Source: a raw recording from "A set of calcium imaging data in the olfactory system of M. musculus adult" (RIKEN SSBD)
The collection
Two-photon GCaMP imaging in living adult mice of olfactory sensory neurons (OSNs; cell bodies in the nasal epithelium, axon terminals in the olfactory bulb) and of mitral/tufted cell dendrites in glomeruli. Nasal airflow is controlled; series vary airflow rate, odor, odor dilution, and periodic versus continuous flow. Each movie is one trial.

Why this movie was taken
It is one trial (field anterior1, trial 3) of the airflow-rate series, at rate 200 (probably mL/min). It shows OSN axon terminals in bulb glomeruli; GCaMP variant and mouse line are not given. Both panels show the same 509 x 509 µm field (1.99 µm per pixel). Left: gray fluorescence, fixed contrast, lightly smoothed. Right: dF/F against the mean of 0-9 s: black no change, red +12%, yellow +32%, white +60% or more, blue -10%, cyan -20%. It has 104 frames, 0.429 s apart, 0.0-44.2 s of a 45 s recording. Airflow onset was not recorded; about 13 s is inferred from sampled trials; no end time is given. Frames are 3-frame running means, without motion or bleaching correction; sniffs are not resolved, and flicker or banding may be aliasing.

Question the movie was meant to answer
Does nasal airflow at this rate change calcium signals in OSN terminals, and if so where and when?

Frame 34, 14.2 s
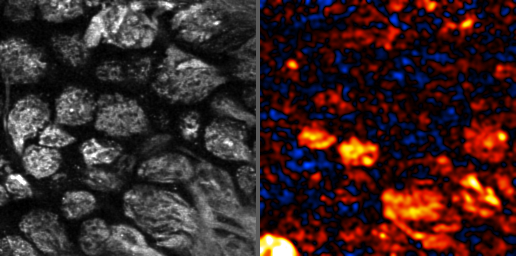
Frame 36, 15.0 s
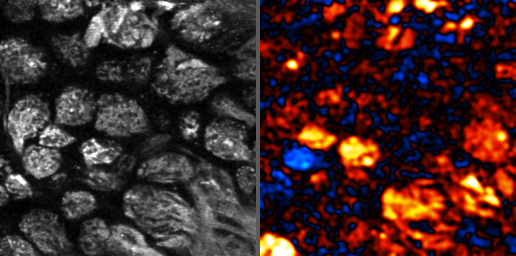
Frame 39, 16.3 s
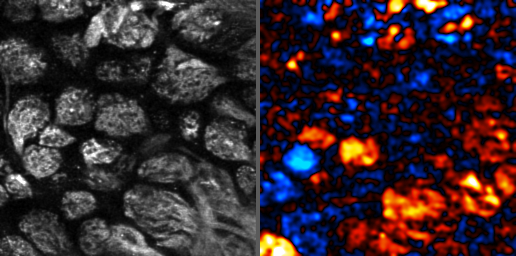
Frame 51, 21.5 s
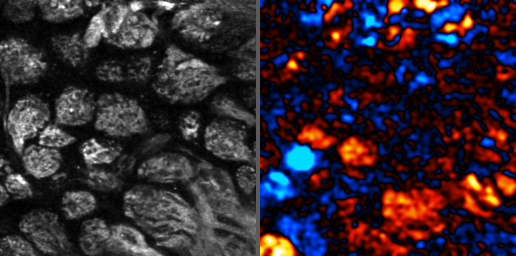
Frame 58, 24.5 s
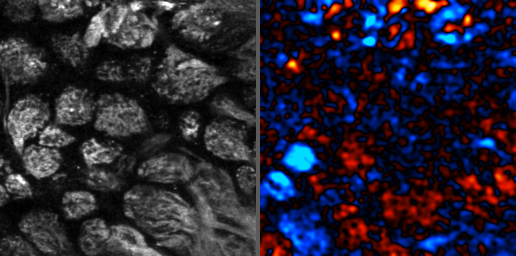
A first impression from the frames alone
One receptor channel is strongly suppressed by flow, bordering an excited one. Seen: the decrease fills the round glomerulus to its border by 15.0 s, reaches the -20% display limit by about 18 s and stays there during the response, while the touching small glomerulus is excited. The notes report the same site in a rate-300 trial of this field. Established: OSNs can fire tonically, and GABA-B and D2 receptors can reduce presynaptic calcium entry. Inference: either tonic firing falls (ambient odor washed out, or inhibition in the epithelium), or juxtaglomerular interneurons driven by the excited neighbour suppress these terminals. The touching geometry makes local lateral presynaptic inhibition worth testing.

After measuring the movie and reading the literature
Airflow dims one smell channel's nerve terminals
In one mouse and one imaged field, in both of two trials, nasal airflow reversibly dimmed the nerve terminals filling about two thirds of one round cluster by about a third, with a sharp edge inside the cluster; the cause was not tested.

What could not be tested comes first: no drug, scrubbed-air, cell-body, no-flow or reference-channel data exist here, so the cause is open. The evidence is two trials of one field in one animal.

Nasal airflow excites several glomeruli in this field, but one bright round glomerulus goes the other way in 2 of 2 trials. It falls to about -25% at rate 200 and -33% at rate 300, against a baseline SD near 2.5%. It recovers over several seconds, though at 300 it stays near -7% until about 41 s. Outside the disturbed top strip, only one other glomerulus is suppressed in both trials.

The description needs one correction. About two thirds of the round profile dims, while a crescent along its lower rim barely changes. With the domain drawn in the first half of the response and measured in the second, core and crescent read -30% and -4% at 200, -39% and -1% at 300. The map correlates at 0.96 between trials. Either two glomeruli abut, or one holds two axon populations.

The display could exaggerate but not create this. The traces come from the gray panel, which is a 3-frame mean, lightly smoothed. Averaging blurs onset by about a frame and smoothing softens the edge. Pixel pattern is kept within core and crescent, background glow is far too small to cancel a dip, and baseline pseudo-events mark no pixels. Motion and focus are therefore poor explanations, though not formally excluded.

Of the first reader's two causes, I favour a fall in tonic drive, by inference. Depth does not decline away from the excited neighbour. Another glomerulus touching that neighbour is not suppressed, and the dip deepens while the neighbour adapts. Against me: suppression starts about 1.3 s after excitation, target and neighbour both change more at 300, baseline brightness does not predict suppression, and in the 300 trial suppressed regions touched excited ones somewhat more often (3 of 10 against 1 of 22, p 0.08), a hint that fades without the top strip. Lateral or wider circuit inhibition of tonically active terminals survives.

The record has no text, and the probable source, Iwata et al. 2017, was not readable. The nearest paper opened, PMC13116878, describes basal glomerular activity set partly by airflow and notes that it permits decreases; odor-evoked decreases in sensory terminals or neurons are also in print. What may be new is a flow-step decrease with a sharp internal border, a new case of a known kind.

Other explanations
1. Local presynaptic inhibition from the touching excited glomerulus (GABA-B/D2), about 15%. For: contact; 1.3 s lag; both grow with rate; in the 300 trial 3 of 10 regions in contact (12 um dilation) were suppressed against 1 of 22 not in contact (Fisher p 0.08). That hint is carried by the top strip: without it 1 of 5 against 1 of 18 (p 0.40). At 200 it is 1 of 5 against 5 of 35 (p 1.0), and at wider contact limits p is 0.28-1.0. Against: no distance gradient in the core; the other large glomerulus touching the same neighbour is about -2% at 200 and +5% at 300 late in flow; dip deepens while the neighbour adapts. With one target pair the contact test has almost no power. A slow metabotropic effect acting only on tonically active terminals is not excluded.
2. Broader bulbar or centrifugal presynaptic inhibition of tonically active terminals, about 17%. For: lag, slow recovery, scattered sites. Most non-responders stay near zero, but that is expected if they are not tonically active, so it is untestable here.
3. Axial motion, haemodynamics or bleaching, about 5%. Against: pixel pattern kept in core and crescent, sharp internal edge, same in 2 of 2 trials. No reference channel. The top strip does look motion-affected, and the 300 target stays about -7% after flow.
4. Intracellular pH or other non-calcium change in GCaMP brightness, about 3%; untested.
Crescent: one glomerulus with two axon populations, or two abutting glomeruli cut by one plane; a single plane cannot tell.

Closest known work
Nearest opened: PMC13116878 (passages read). Glomeruli have stable, different basal activity, partly from endogenous and airflow-evoked OSN spiking, with a small ambient-odor part; some rise or fall slightly with air changes, and it says basal activity permits graded decreases. Differs: Twitch-2B, awake, slow manipulations. What is left as new: a flow-step decrease in OSN terminals with a sharp internal border.
PMC7335155 (passages read): OMP-GCaMP3; inhibitory responses more easily detected in glomeruli than in OSN somata; GABA-B/D2 named as an alternative. Differs: odors at constant 100 mL/min carrier.
PMC11021479 (passages read): some OSNs decrease to odor mixtures. Differs: odor.
PMC3578271 (passages read): odor-inhibited glomeruli and clustered inhibited juxtaglomerular cells, attributed to bulb circuitry; differs: OGB-1, mixed elements, odor. It speaks for a circuit cause in that preparation.
PMC6265328 (passages read): about 4.8% of glomeruli in OMP+/- and OMP-GCaMP3 mice have functional microdomains; co-innervation was shown chiefly in OMP nulls. Differs: odor panel.
PMC6597857 (passages read): clean-air inhalation suppresses some tufted cells; postsynaptic.
Inagaki et al. 2020: seen only as a citation, not opened.

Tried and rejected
- "Dip fills the glomerulus to its border": rejected in 2 of 2 trials.
- Crescent made by background glow cancelling a dip: rejected. Dark-ring change is -0.0005 and +0.003 against about -0.13 needed.
- Domain made by thresholding noise: rejected; pseudo-events mark 0%.
- Detector offset: subtracting 0-0.04 changes core from -30 to -32% and -39 to -42%; crescent unchanged.
- Depth falls off from the neighbour: not seen in the core. An apparent north-south gradient reflects the lower crescent.
- Contact with excited regions predicts suppression: not significant, but p 0.08 in one of 12 variants, and segmentation differs between trials.
- High baseline predicts suppression: no.
- The first trace script crashed after its early checks; rerun in a check. Searches ran out, so microdomains and mechanosensitivity were not searched separately.

